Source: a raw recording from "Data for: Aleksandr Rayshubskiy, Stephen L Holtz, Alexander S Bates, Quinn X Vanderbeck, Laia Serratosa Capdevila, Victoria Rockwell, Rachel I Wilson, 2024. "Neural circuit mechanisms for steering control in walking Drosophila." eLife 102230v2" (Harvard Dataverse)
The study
The authors investigate neural circuits that control steering in walking Drosophila. This part of the deposit holds 177 volumetric two-photon trials of the central complex, from four experimental and four control flies.

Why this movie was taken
It is one trial of that collection, not chosen for its content, and may be uneventful. It shows experimental fly 17, trial 24, inferred to be tethered on a ball. Labels suggest GCaMP6f in E-PG compass neurons and the ATP-gated channel P2X2 in P-EN1 neurons; controls lack the P-EN1 driver. Pump puffs, presumably ATP to activate P-EN1, are inferred from an unlabelled rig channel at 8.8, 29.5 and 49.4 s; substance, dose and site are not recorded. Top: green, inferred GCaMP6f; magenta, red detector, source unknown. Bottom: green dF/F of the same field, black-red-yellow-white for 0 to 3.3, with each pixel's 20th percentile as baseline. There are 250 frames, 0.2421 s each (60.5 s). Each averages 3 volumes of 16 planes, so depths overlap. Images are smoothed, with no motion correction, so brain movement can alter dF/F. The neuropil is not named; orientation and scale are unknown; walking is not shown.

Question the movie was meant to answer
How is activity in the presumed E-PG neurons distributed over time, and does it change in any way around the puffs?

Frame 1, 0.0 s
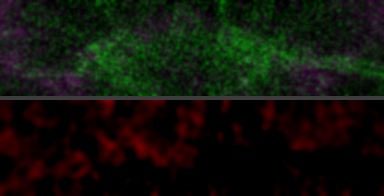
E-PG neurons carry the fly's internal compass: in other work, each samples a wedge of the ellipsoid body and projects to a glomerulus of the protocerebral bridge and to the gall (PMC5440168), and recurrent excitation with broad inhibition confines activity to one bump in the ring, mirrored as a peak in each half of the bridge. P-EN neurons return bridge activity to neighbouring ellipsoid body sectors, so turning-related imbalance between left and right P-ENs rotates the bump. Here P-EN1 cells presumably carry P2X2, a cation channel that ATP opens. The puffs therefore ask whether forcing P-EN1 activity recruits or moves E-PG activity, which GCaMP6f reports as calcium.

At this moment, almost nine seconds before the first inferred puff, the E-PG population looks weakly active. GCaMP6f outlines two sloping bands of neuropil flanking a dimmer middle, with fibres leaving at the sides. This best fits the two sides of the ellipsoid body ring, cut off below by the field edge, with side processes perhaps bound for the gall; two arms of the bridge are a less likely reading. Much of the signal is resting fluorescence: the brighter stretches of one band show almost no dF/F. The modest rise along the inner part of the other band is no larger than the low patches outside the neuropil, so noise could explain it. One frame cannot establish a heading signal.

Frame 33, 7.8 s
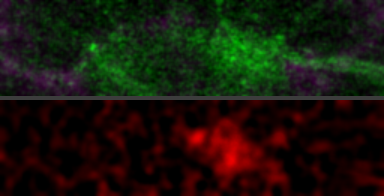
The E-PG population fires in spontaneous bouts before the first inferred puff, so puffs need not cause the rises seen so far. In the inner part of the band that continues into the long lateral process, calcium peaks at 0.7 s with dF/F a little above 1, fades by 2.2 s, and flickers faintly at 4.1–4.6 s before a broader rise at 7.8 s, again with dF/F of roughly 1. The brain slips sideways at 0.7–1.0 s, but by only about 2% of the neuropil's width, and the first rise outlasts the slip. At 7.8 s landmarks hold still while raw GCaMP6f brightens in the same place, so both are probably real calcium entry. The fall within about 1.5 s fits GCaMP6f decay after firing stops.

This may be a compass bump strengthening, or returning to these wedges as the fly turns, but without walking data neither can be tested. The opposite band shows no comparable peak at 7.8 s, which further weakens the bridge alternative, where a mirrored peak is expected; a single bump suits the ellipsoid body.

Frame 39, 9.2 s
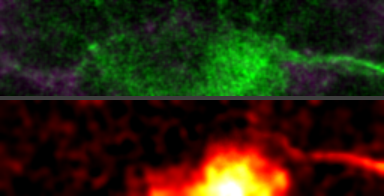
The E-PG population responds strongly just after the first inferred puff, at a place different from the bout before it. That bout peaks modestly around 8.3–8.5 s and is fading by 8.7 s. At 9.0 s calcium rises in a neighbouring territory toward the lower edge of the neuropil, and by 9.2 s dF/F there is near the top of the scale, spreading toward the middle. The earlier site has fallen close to baseline, and the opposite band barely responds.

This is what P-EN1 drive should do if ATP opened P2X2: excite a new set of E-PGs, while inhibition suppresses the old bump. But the old bump began fading around puff onset, and one puff cannot exclude coincidence or a mechanical effect. Raw GCaMP6f rises while landmarks stay put, arguing against lateral brain movement.

The long lateral process also lights up as a thin fibre, so the active E-PGs probably include its axons, perhaps those that run to the gall.

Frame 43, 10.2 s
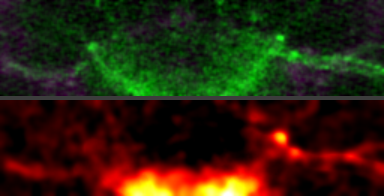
The E-PG response first strengthens where it began, then spreads along the lower neuropil into the opposite half, as a compass bump pushed around the ring would. Calcium on the first side peaks at 9.5–9.7 s, beyond the display range, and then declines. A weak tongue already reaches just past the middle at 9.2–9.5 s; the other half's lower part then climbs strongly from 9.7 s and matches the first side by 10.2 s.

The two peaks may be one moving bump, its old site still fading because GCaMP6f decays slowly, or two groups of E-PGs active together. The latter would partly revive the bridge alternative. P-EN1 drive is a plausible mover, but so is a turn by the fly.

The first lateral process dims after about 9.7 s while its counterpart on the other side gains weak signal, perhaps showing recruitment of different axons. Two spots at the first process's root stay high, perhaps neurites with slower calcium clearance; a small focus shift could also sharpen these fibres.

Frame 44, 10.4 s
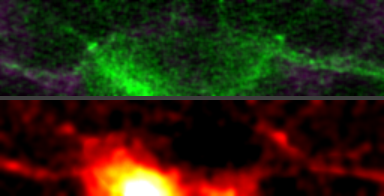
The E-PG bump has now mostly crossed into the second half of the neuropil. Calcium there climbs beyond the display range and spreads up that band, while the first half drops within one frame from near the top of the scale to a weak remnant. This supports the moving-bump reading of the two peaks at 10.2 s: the first was probably the fading trace of the old position. It weakens the idea of two E-PG groups staying active together, and with it the mirrored-bridge reading.

Such a steep fall suggests that the first E-PGs have nearly stopped firing, probably under the ring's broad inhibition as the new group wins. Raw GCaMP6f shows the same exchange, too large for the slight changes in the fine fibres to explain.

The shift comes about 1.6 s after the inferred puff, so lingering P-EN1 drive or a turn could be responsible. The spots at the first process's root also dim, so any slow calcium clearance there was brief.

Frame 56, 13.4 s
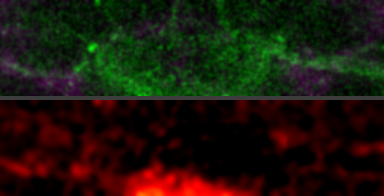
The E-PG bump stops travelling and weakens in place. After reaching the second half, its calcium peak stays near the same spot from 10.4 to 12.4 s, while activity withdraws from the upper band first and dF/F falls from beyond the scale to roughly 1–1.5 by 13.4 s. What remains forms a broad, low rise along the lower edge toward the middle, so the bump may be flattening or starting to drift back. It has not returned to its pre-puff site.

This fade takes about 3 s, much slower than the first half's collapse and GCaMP6f's own decay. These E-PGs probably keep firing at a falling rate, as expected if ATP washes out and P-EN1 drive wanes, though the fly slowing or stopping could do the same. The neuropil is cut off at this edge, so some of the bump may also be leaving view.

The lateral process on this side stays active through 12.9 s and its root spot peaks around 11.4–12.4 s, consistent with continued E-PG output; a small focus shift could contribute.

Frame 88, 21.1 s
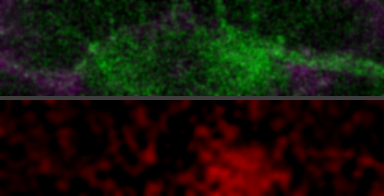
The E-PG bump drifts back into the first half with no new puff, so the circuit can move it without a fresh ATP pulse. From 13.4 to 17.3 s, calcium forms a low, broad strip along the cut-off lower edge, spanning both halves. At 18.5 s it strengthens on both sides of the middle, with dF/F near 2. By 19.9 s the second half is near baseline and only the first remains active. By 21.1 s a weak patch has spread partway up that band, still well short of the pre-puff site. This favours the drift suggested at 13.4 s, and that fade may have been partly movement out of view rather than waning drive.

The first half's lateral process brightens slightly at 19.9 s while the other stays dim, consistent with axons following their active E-PGs.

Lower dF/F at 21.1 s need not mean weaker firing: raw GCaMP6f is bright there, over a high baseline. A turn or relaxation after the puff could explain the return.

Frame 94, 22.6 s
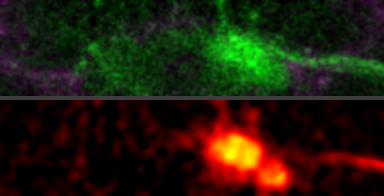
The E-PG bump re-forms strongly in the first half, about 7 s before the next inferred puff. Calcium first falls back to a weak strip along the lower edge by 21.6 s, so the upward spread at 21.1 s was brief. It then climbs from 21.9 s, and its peak shifts up the band as dF/F reaches about 2.5 by 22.6 s. Raw GCaMP6f brightens over the same stretch while the opposite band stays near baseline, as recurrent excitation and broad inhibition would produce.

A smaller focus appears at the outer lower end from 22.1 s. It may be neighbouring wedges of one bump, since raw signal is continuous between them and uneven baselines can split a dF/F peak. The lateral process also rises, consistent with E-PG output, though a small focus shift may sharpen it.

Strong calcium without a new puff means amplitude alone cannot identify P-EN1 drive. The fly turning or walking faster could explain this rise, but neither is shown.

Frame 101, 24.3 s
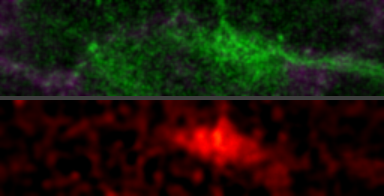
The E-PG bump loses strength but largely keeps its place, unlike after the puff, when the first half's collapse came with activation of the second. Calcium peaks at 22.8 s with dF/F near 2.5, eases at 23.1 s, then drops to about 1 by the next frame and holds near that level. Because the second half stays near baseline, no visible E-PG group has taken over. The drop fits GCaMP6f decay after a sudden cut in firing, and the low plateau suggests these cells still fire. In other work, E-PG activity scales with movement, so the fly may have slowed; a brief depth shift could exaggerate the drop.

The outer focus outlasts the main peak's first decline, then falls with it, which favours neighbouring wedges of one bump. The lateral process also dims, as expected if E-PG axons carry less activity. By 24.3 s calcium has shifted slightly toward the middle, perhaps the start of a drift, but one frame cannot establish it.

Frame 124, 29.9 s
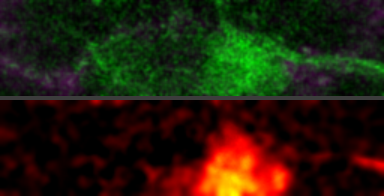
The E-PG population responds to the second inferred puff much as it did to the first. The bump is strong in the upper, inner part of the first half at 28.2–28.7 s, with dF/F near 2.5, but has already weakened to about 1.2 by 29.4 s. By 29.9 s, about 0.4 s after the puff, calcium peaks at the lower edge instead, again near 2.5, while the old site weakens further without yet falling silent. Raw GCaMP6f shows the same move. Repetition makes coincidence less likely and fits P-EN1 drive recruiting new E-PGs while inhibition suppresses the old ones. The old bump was fading before this puff, so inhibition need not explain all of its loss, and a turn or a mechanical puff effect remains possible.

Earlier, the bump drifts toward the middle at 24.5–25.8 s, disappears throughout the visible neuropil by 26.2 s, then re-forms at 27.0 s a little farther out, close to where it was at about 24 s. The E-PGs may have paused and the network restored roughly the same position, though a brief excursion out of view or depth shift could look similar.

The far lateral process now brightens, probably reflecting axonal calcium, though slight fibre movement could contribute.

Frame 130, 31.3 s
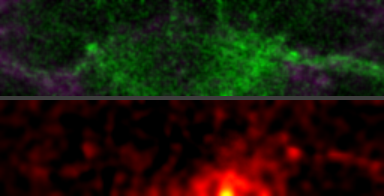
The E-PG response to the second puff grows for another half second, then contracts toward the lower edge without crossing into the second half. Calcium there passes the display range by 30.1–30.4 s, stays high through 30.9 s, and by 31.3 s remains strong only in a small patch at the cut-off margin. The loss is quick enough for GCaMP6f decay after firing falls sharply, and raw GCaMP6f dims with it.

Both puffs were thus followed by strong recruitment at this lower site, but the aftermath differs: at a similar delay after the first, the second half was already intensely active, whereas now its lower edge never exceeds dF/F of about 0.5. The response does edge toward the middle as it fades, in the same direction round the ring as after the first puff. P-EN1 drive may have faded before pushing the bump further, a turn may have differed, or the bump may be slipping past the edge, where E-PGs are invisible.

The lateral process and beads near its root brighten through 30.4–30.9 s, then dim, consistent with axonal calcium following the bump.

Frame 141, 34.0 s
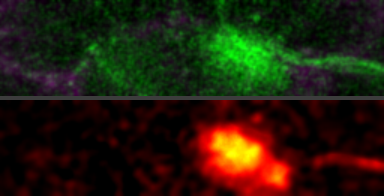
The E-PG bump lingers weakly after the second puff response, then sweeps up the first half, back toward the place it held before the puff. Calcium at the lower edge drops to a weak remnant by 32.3 s but never vanishes. A low rise spreads up the band at 33.0 s and shrinks back by 33.5 s. Within the next half second, dF/F climbs from about 1.3 to 2.5 and the peak moves up the band, with raw GCaMP6f brightening in the same place, as the lower edge clears. At 34.0 s it still sits slightly outward of the pre-puff site.

Such an abrupt, confined rise fits recurrent excitation amplifying one E-PG group while inhibition restrains the others; the second half stays near baseline. The main peak and outer focus repeat the 22.6 s pattern, suggesting that much the same wedges are active, and again the bump climbs from the lower edge.

Coming 4.5 s after the puff, this looks more like recovery of the earlier heading position, or a turn, than direct P-EN1 drive. The lateral process brightens from 33.5 s, slightly ahead of the main rise, so fibre movement may add to its axonal calcium.

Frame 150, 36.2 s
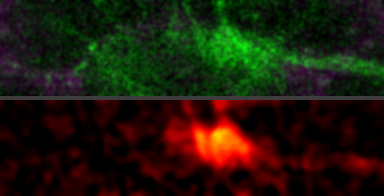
The E-PG bump strengthens, creeps toward the middle of the neuropil and then weakens, all without a new puff. Calcium climbs to dF/F of about 3 by 34.5–35.0 s. Meanwhile the outer focus fades and an inner shoulder appears at 34.7 s, so E-PGs on the leading side are recruited as those on the trailing side drop out. This supports the outer focus being part of the same bump. Such a small, graded shift resembles a slow turn more than the abrupt relocation after each puff, though walking is not shown.

From 35.0 s the peak falls to about 2 by 36.2 s, more slowly than GCaMP6f decay alone, so these cells probably keep firing at a falling rate. The second half stays near baseline, so no visible rival has taken over.

A thin process rising from the neuropil lights up from 34.5 s while the lateral one fades after 35.0 s. It may be an E-PG neurite, perhaps running toward the bridge, but its patchy signal means slight focus shifts could contribute.

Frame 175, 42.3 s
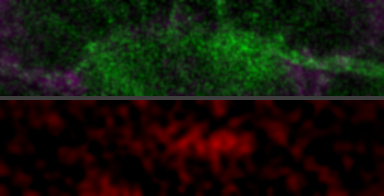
The E-PG bump holds one position for about four seconds, then nearly goes out without a new puff. From 36.2 to 40.3 s, calcium stays in the upper, inner first half with dF/F wavering around 2, so the decline I described at 36.2 s levels off and the creep toward the middle goes no further. GCaMP6f cannot hold calcium signal this long without continued firing, so recurrent excitation is probably sustaining these E-PGs, as expected when heading is stable.

Calcium falls to roughly 1.5 by 41.3 s and is weak by 42.3 s, with raw GCaMP6f dimming too. The bump fades in place, and the second half stays at noise level, so no visible E-PG group takes over. The E-PGs may have quietened as the fly stopped walking, as in other work, or the bump may have moved out of view; a slight depth shift could contribute.

The rising process stays bright through 40.3 s and dims with the bump, which favours an E-PG neurite.

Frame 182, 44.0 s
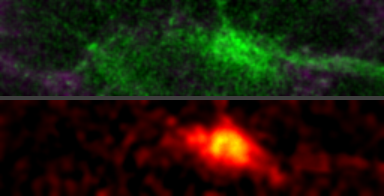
The E-PG bump reignites where it dimmed, about 5 s before the next inferred puff. Calcium lingers as a weak patch in the upper, inner first half until 43.5 s, then climbs within two frames to dF/F above 2 by 44.0 s, with raw GCaMP6f brightening in the same place. No other visible E-PGs become active, so the excursion out of view I considered at 42.3 s now looks less likely than a pause in place.

GCaMP6f would have lost most of its signal over that lull, so the persistent patch suggests that these E-PGs kept firing weakly. Such residual activity could hold the heading position and give recurrent excitation a seed to amplify. In other work, E-PG activity rises with movement, so the fly may have resumed walking.

The bump first appears broad at 43.7 s, then concentrates centrally by 44.0 s, as inhibition among E-PG groups could produce. The rising process brightens too, again consistent with an E-PG neurite.

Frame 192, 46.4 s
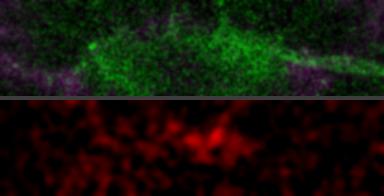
The E-PG bump holds for just over a second, edges toward the middle of the neuropil, then nearly goes out again about 3 s before the next inferred puff. Calcium stays at dF/F of roughly 2.3–2.8 through 45.2 s. Over that time its outer tail withdraws and its inner side strengthens, so neighbouring E-PGs probably exchange activity, as in a slight turn.

Calcium then eases to about 1.6 by 45.7 s, lingers near 1.5 until 46.2 s and is only a weak patch by 46.4 s. The first decline is gradual, so firing probably tapered and then persisted at a lower rate, while the final step is quick enough for GCaMP6f decay after firing falls sharply. Raw GCaMP6f fades too, and no clear peak arises in the second half.

This second lull in place strengthens the idea of a network that falls quiet without moving its bump, perhaps as the fly stops walking, though a departure out of view remains possible. The rising process dims with the bump, again favouring an E-PG neurite.

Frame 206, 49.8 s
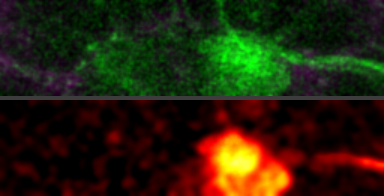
The E-PG population goes from near silence to a strong, broad response around the third inferred puff. At 49.3 s, just before it, calcium is barely above baseline; by 49.8 s dF/F approaches 3 and activity reaches the cut-off lower edge. The second half stays near baseline, and raw GCaMP6f shows the same rise.

Before this, the bump reignites at its usual upper, inner site, reaching dF/F of about 2 by 47.6 s, then fades by 49.3 s. Abrupt recovery from a lull is therefore not unique to puffs. Location is the better evidence: all three puffs were followed by recruitment toward the lower edge, whereas the recent spontaneous bouts stayed higher. This fits P-EN1 drive, though part of the old site is active too, so this is expansion with a shifted peak rather than clean relocation.

The far lateral process brightens again, consistent with E-PG axonal calcium, but it also sharpens, so puff-related brain movement or a focus shift may contribute.

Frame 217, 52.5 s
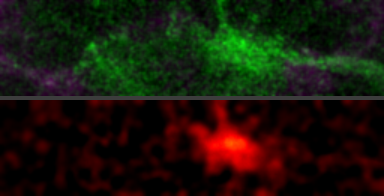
The E-PG response to the third puff moves from its broad start to the lower edge, then shrinks back up the band to leave the bump weakly near its pre-puff site. Calcium passes the display range across much of the first half by 50.3 s. At 50.8 s it remains that high only near the lower edge while the upper band weakens, so the expansion I described at 49.8 s was probably an early stage of a shift.

Lower-edge calcium drops sharply by 51.0 s and is nearly gone by 51.5 s, in raw GCaMP6f too, suggesting these E-PGs abruptly stopped firing; a depth shift may exaggerate the drop. The peak meanwhile steps back up the band, reaching the upper part by 51.5 s with dF/F near 1.7. It holds near 2 at 52.0 s and creeps inward to 1.6 by 52.5 s. The upper E-PGs never fell silent, so this is a bump sliding back rather than a new one forming.

All three puffs thus precede a brief lower-site response, but only the first is followed by crossing into the second half. Transient P-EN1 drive could displace the bump before the ring's own input restores heading, though turns could contribute. The lateral process and nearby beads brighten and fade with the response, consistent with E-PG axonal calcium.

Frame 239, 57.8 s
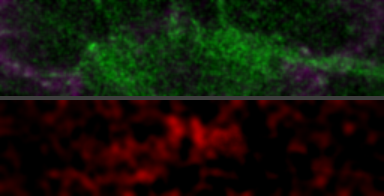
The E-PG bump lapses, then reignites strongly at its pre-puff site and fades while leaning toward the middle of the neuropil. Calcium in the upper, inner first half falls almost to baseline by 54.2 s. By 55.2 s dF/F reaches about 3, and raw GCaMP6f brightens in the same place. Nearly six seconds after the third puff, this is more likely recurrent excitation rebuilding the bump, perhaps as the fly resumes walking, than direct P-EN1 drive. Its return to the same site supports a lasting heading position that the puff displaced only briefly.

The decline to about 2 at 56.1 s and below 1 at 56.9 s is slow enough to suggest firing tapers off. Outer E-PGs fall silent first, leaving a weak inner remnant at 57.8 s. A faint rise reaches the second half, but it is close to noise, so a slow turn or a flattening bump is only a guess. The rising process brightens and dims with the bump, again consistent with an E-PG neurite.

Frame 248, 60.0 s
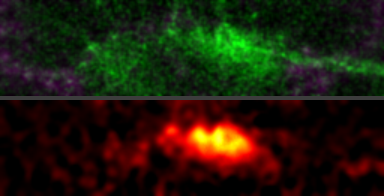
The E-PG bump goes almost silent, then reignites in the upper, inner first half, more than 10 s after the third puff. The inner remnant disperses to near noise by 58.6 s, and calcium stays minimal through 59.3 s. A broad, low rise spans the middle at 59.8 s, with dF/F near 1. One frame later it exceeds 2.5 in the first half while a faint rise lingers in the second half, and raw GCaMP6f brightens in the same place. As at 43.7–44.0 s, this fits recurrent excitation amplifying one part of a diffuse start, while inhibition holds the rest down.

The bump sits between the inner remnant of 57.8 s and the 55.2 s site, so the lean toward the middle largely, but not wholly, reverses. This lull leaves no clear calcium patch at the site, so the visible residual activity I proposed at 44.0 s may not be needed: weaker firing, or visual input through ring neurons as in other work, could restore the position. Resumed walking remains a plausible trigger.

The rising process does not clearly brighten this time, which weakens its reading as an E-PG neurite that follows the bump.

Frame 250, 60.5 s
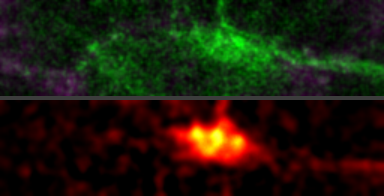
The E-PG bump holds at its upper, inner site as the trial ends, with dF/F staying near 2.5, while the faint second-half signal falls back to baseline by 60.3 s. The rapid ignition thus settles at once into a stable bump, as expected once recurrent excitation and broad inhibition balance. Its peaks vary slightly but take no consistent direction, so this half second shows no turn-like drift.

The rising process brightens at 60.3–60.5 s, just after the bump, so my doubt at 60.0 s was premature and an E-PG neurite is again plausible. It also sharpens along with the lateral process, so a slight focus shift may contribute.

Across the trial, E-PG activity often pauses and re-forms without puffs, so strength alone does not mark P-EN1 drive. The repeated lower-edge response after all three puffs is the better evidence for it, though turns, mechanical effects and out-of-view activity cannot be excluded from this trial alone, without walking data.

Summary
E-PG neurons form the fly's compass: in other work, recurrent excitation and broad inhibition keep one activity bump, which P-EN neurons rotate. The presumed E-PG calcium here mostly behaves like one such bump, probably in a partly visible ellipsoid body. It flares at 7.8–8.5 s in the upper, inner first half of the neuropil. After the puff at 8.8 s it shifts to the lower edge (9.0–9.7 s), crosses into the second half by 10.4 s, weakens to a strip along the edge at 13.4 s and returns to the first half by 19.9 s, climbing the band from 21.9 s. It drifts toward the middle and disappears by 26.2 s, then re-forms by 27.0 s. After the puff at 29.5 s it peaks at the lower edge (29.9–30.9 s), contracts there by 31.3 s, and sweeps back up the band at 33.5–34.5 s. The third puff, at 49.4 s, brings a broad response that concentrates at the lower edge by 50.8 s and slides back up by about 52 s. Between puffs the bump holds, creeps, nearly disappears (46.4 s) and reignites, ending strong at the upper site (60.5 s).

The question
The movie answers this partly. Activity is intermittent and usually concentrated in the upper, inner first half, with strong spontaneous bouts (22.6, 34.5–35.0, 44.0, 55.2 and 60.5 s). Activity also changes after every puff: lower-edge calcium reaches half its peak within about 0.3–0.5 s and goes beyond the display range, while no comparable jump occurs away from the puffs. Location distinguishes these responses better than strength. The aftermath varies, since only the first puff is followed by crossing into the second half (10.4 s). Another trial of the same fly (trial 34) gives the same fast lower-site response to three more puffs, none with a crossing. A driverless control (fly 01, trial 10, nine puffs) is less consistent: its lower-edge rises are smaller, only two follow a puff quickly from a flat baseline, two begin before the pulse, five come late or not at all, and others occur without puffs. This favours P-EN1 drive moving the bump, but does not prove it: one control trial at unknown dose is thin, some of its rises do follow puffs, walking is not shown, puffs are inferred, and turns, mechanical effects or activity out of view could contribute.

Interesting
1. The bump nearly vanishes, then often reignites close to where it was (26.2–27.0, 42.3–44.0 and 58.6–60.0 s), though not always in exactly the same wedges. Weak firing below detection, or visual input through ring neurons, might preserve heading. I am fairly sure of the pattern, not the cause; in a control with no puff logged (fly 02, trial 19), the bump fades on one side and re-forms on the other, so return is not guaranteed. Recording walking and repeating in darkness, with full-depth imaging, would test it.

2. The bump starts near the same site before each puff, moves the same way round the ring, and later returns, yet crosses only after the first. Dose, a coincident turn or walking state could set how far it goes. P-EN1 desensitisation seems less likely, since the third lower-edge response is as strong as the first and trial 34's first puff gives no crossing. Confidence is low. Measuring P-EN1 calcium while varying puff dose, interval and bump position, with driverless controls, would help.

3. The lateral and rising processes often brighten with the bump, suggesting that E-PG output follows its position; E-PGs are known to project to the bridge and gall (PMC5440168). Confidence is moderate to low, because focus shifts also sharpen these fibres and the rising process did not clearly brighten at 60.0 s. Labelling single E-PGs and imaging with motion correction and a calcium-insensitive reference would test this.

